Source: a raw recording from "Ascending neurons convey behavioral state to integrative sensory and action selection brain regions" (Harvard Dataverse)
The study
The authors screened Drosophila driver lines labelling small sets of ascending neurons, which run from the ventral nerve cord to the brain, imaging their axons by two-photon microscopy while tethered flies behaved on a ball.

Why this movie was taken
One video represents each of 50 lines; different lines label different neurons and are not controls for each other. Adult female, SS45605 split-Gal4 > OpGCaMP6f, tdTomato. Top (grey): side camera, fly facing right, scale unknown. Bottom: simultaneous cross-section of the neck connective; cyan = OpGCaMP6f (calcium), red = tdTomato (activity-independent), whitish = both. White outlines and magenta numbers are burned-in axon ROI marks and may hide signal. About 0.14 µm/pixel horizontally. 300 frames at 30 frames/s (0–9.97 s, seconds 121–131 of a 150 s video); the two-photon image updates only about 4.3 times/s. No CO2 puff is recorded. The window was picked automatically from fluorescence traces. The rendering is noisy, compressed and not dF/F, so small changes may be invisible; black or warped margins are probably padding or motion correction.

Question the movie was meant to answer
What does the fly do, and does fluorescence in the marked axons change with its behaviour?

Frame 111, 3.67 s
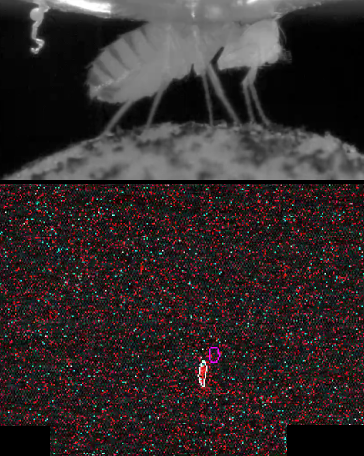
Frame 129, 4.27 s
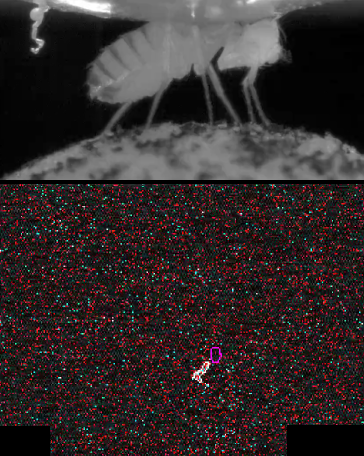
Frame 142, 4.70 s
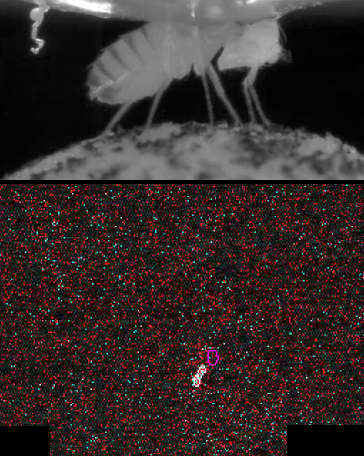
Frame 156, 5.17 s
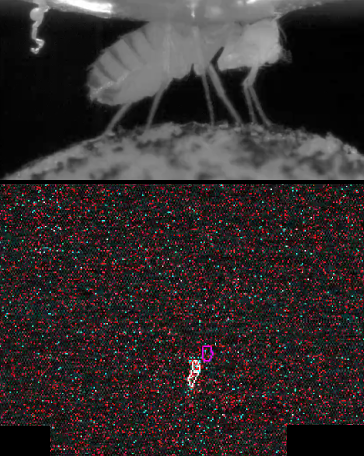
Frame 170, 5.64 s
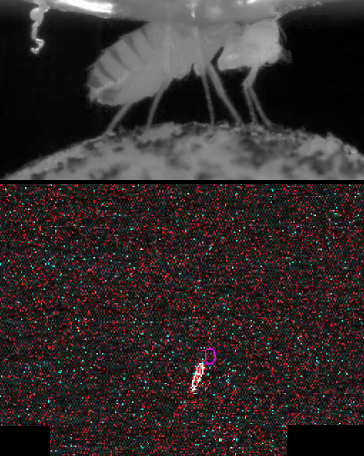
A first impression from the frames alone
Axon 0 calcium rises as the ball-and-leg bobbing stops. Frames: OpGCaMP6f in axon 0 is low in every two-photon image before about 4 s. It is judged about three times higher above background from 4.07 s and stays raised through the image shown from 5.70 s, while tdTomato does not brighten. The last full dip of the ball is at about 3.8 s, and no foot steps. Knowledge: many ascending neurons report behavioural state. Inference: the neuron may signal entry into stillness, or be released from inhibition that lasts while the legs are rhythmically loaded. This would be an off-type or transition signal, not a movement signal. There is only one event, and the burned-in outline covers much of the profile.

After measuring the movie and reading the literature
Neck axon brightens when fly stops pushing ball
In one tethered fly, at the one moment when its rhythmic pushing of the ball stopped, a nerve fibre running towards the brain showed more calcium, which then stayed patchily above its earlier level; whether stopping caused this cannot be tested with a single event.

The test that matters most could not be run: there is one stop, in one fly, without raw images. Whether stopping causes the rise is therefore untested, and so is any release from inhibition.

What is seen is firm. The fly pushes its ball at about 3.5 Hz for four seconds, and the ball edge then moves 0.5 px or less. It does not walk, but a middle-leg tarsus lifts off the ball at times. With the burned-in outline eroded away, axon green rises from 63±12 to 119±19 at 4.07-5.70 s while red stays near 200. Eight of eight images in that window, and none of 18 before it, exceed the early mean by 3 SD. Halo pixels outside the outline agree, sham patches stay flat, and the change persists at matched core size. Allowing for slow drift, the step is less exceptional than shuffling suggested (p=0.013 core, 0.048 halo).

Several results go against a simple rest signal. Green falls near baseline at about 6 s and peaks again at 6.87 s, after a small leg and ball shift. Only 7 of 18 later images are clearly raised, and within either period green does not fall as motion rises. The abdomen sinks and the axon moves down after the stop. Green follows axon height across the movie (Spearman 0.74), and early and late heights barely overlap. Behavioural state survives adjustment only at t=2.6.

Could the processing have made it? Compression refresh did not. Clipped red could hide a modest focus change. The excerpt was picked from fluorescence traces, so a window with a large change is expected, and its match to one behaviour could be chance. Motion correction and shrinking may alter the profile.

Other lines cannot replicate this. At stops, 2 of 7 axons brightened, both in SS51038, with some red increase; three SS51038 axons shifted down without brightening, which weakens a pure shift artefact.

A rest-related ascending neuron remains the leading account at about 50%. The source paper reports rest encoding, details it for SS27485, and proposes inhibition by joint movement. It does not name SS45605 in its text; its per-line plots could not be viewed. Brake ascending neurons have the opposite sign, active in ball pushing. What would be new is low activity during pushing without walking, seen here in one axon once. The authors' dF/F for this line, averaged over all ends of pushing and separately over walking ends and abdomen movements, would decide it.

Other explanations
Tissue shift or focus artefact, about 17%. For: ROI height alone explains 45% of green variance against 55% for state, rank correlation 0.74, and only 1 early image overlaps the later heights, so height matching is nearly impossible. Against: state remains after y, x, area and red (t=2.6, a check, not corrected for autocorrelation); weak height correlation after the stop; red does not brighten, though it is partly clipped; 3 of 5 SS51038 axons shift similarly without brightening.
Posture or abdomen signal, about 16%. For: abdomen sinks in the same period. Against: calcium is up at 4.07 s, before clear lowering at 4.4 s, and does not follow its smooth drop; a 0.5 px drift precedes it.
Small motor act or spontaneous activity that happened to coincide with the stop, about 14%. For: one event; the 6.87 s peak follows a leg and ball shift.
Outline, ROI-shape or compression artefact, about 3%. For: core size varies from 16 to 94 px and early white outlines leak. Against: halo, core-matched images and the frame-121 re-encode (core green 68-70) do not support it.
Proboscis extension, under 1%: none in viewed frames. The pixel proxy is near zero after 4 s; its 50-78 counts before about 1.7 s are unexplained, probably leg.

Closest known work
Nearest: PMC10076225 (opened, by passages). Same screen and indicator; rest ANs rise at rest onset and inhibition by movement is proposed. Differs: in-depth evidence is for SS27485; here SS45605, one event, after ball pushing. Left as new: only that one SS45605 axon was low in 18 of 18 images during pushing without walking and rose at its end.
PMC11446846 (opened, passages): Brake ascending neurons cause halting and their activity correlates with ball-pushing or grooming; opposite sign.
PMC7752136 (opened, passages): 10Bα neurons, some ascending, encode leg vibration and their activation causes pausing; not a rest signal.
PMC10168698 (abstract only): serotonergic neurons inhibited during walk; different cells.
PMC11759409 and PMC12222017 (opened, searched): SS45605 not found.

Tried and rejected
One-pixel erosion leaked the outline (early green about 100) and understated the change; replaced in a check. Independent-image shuffles overstated significance; replaced by autocorrelated surrogates. Surrogates from step-removed residuals gave smaller p (under 0.004) but assume the step. Height matching failed: 1 early image. Averaging all ROIs in other movies hid axon differences; per-axon green, red and height used instead. Literature searches for the line name found nothing. First script failed on an import.

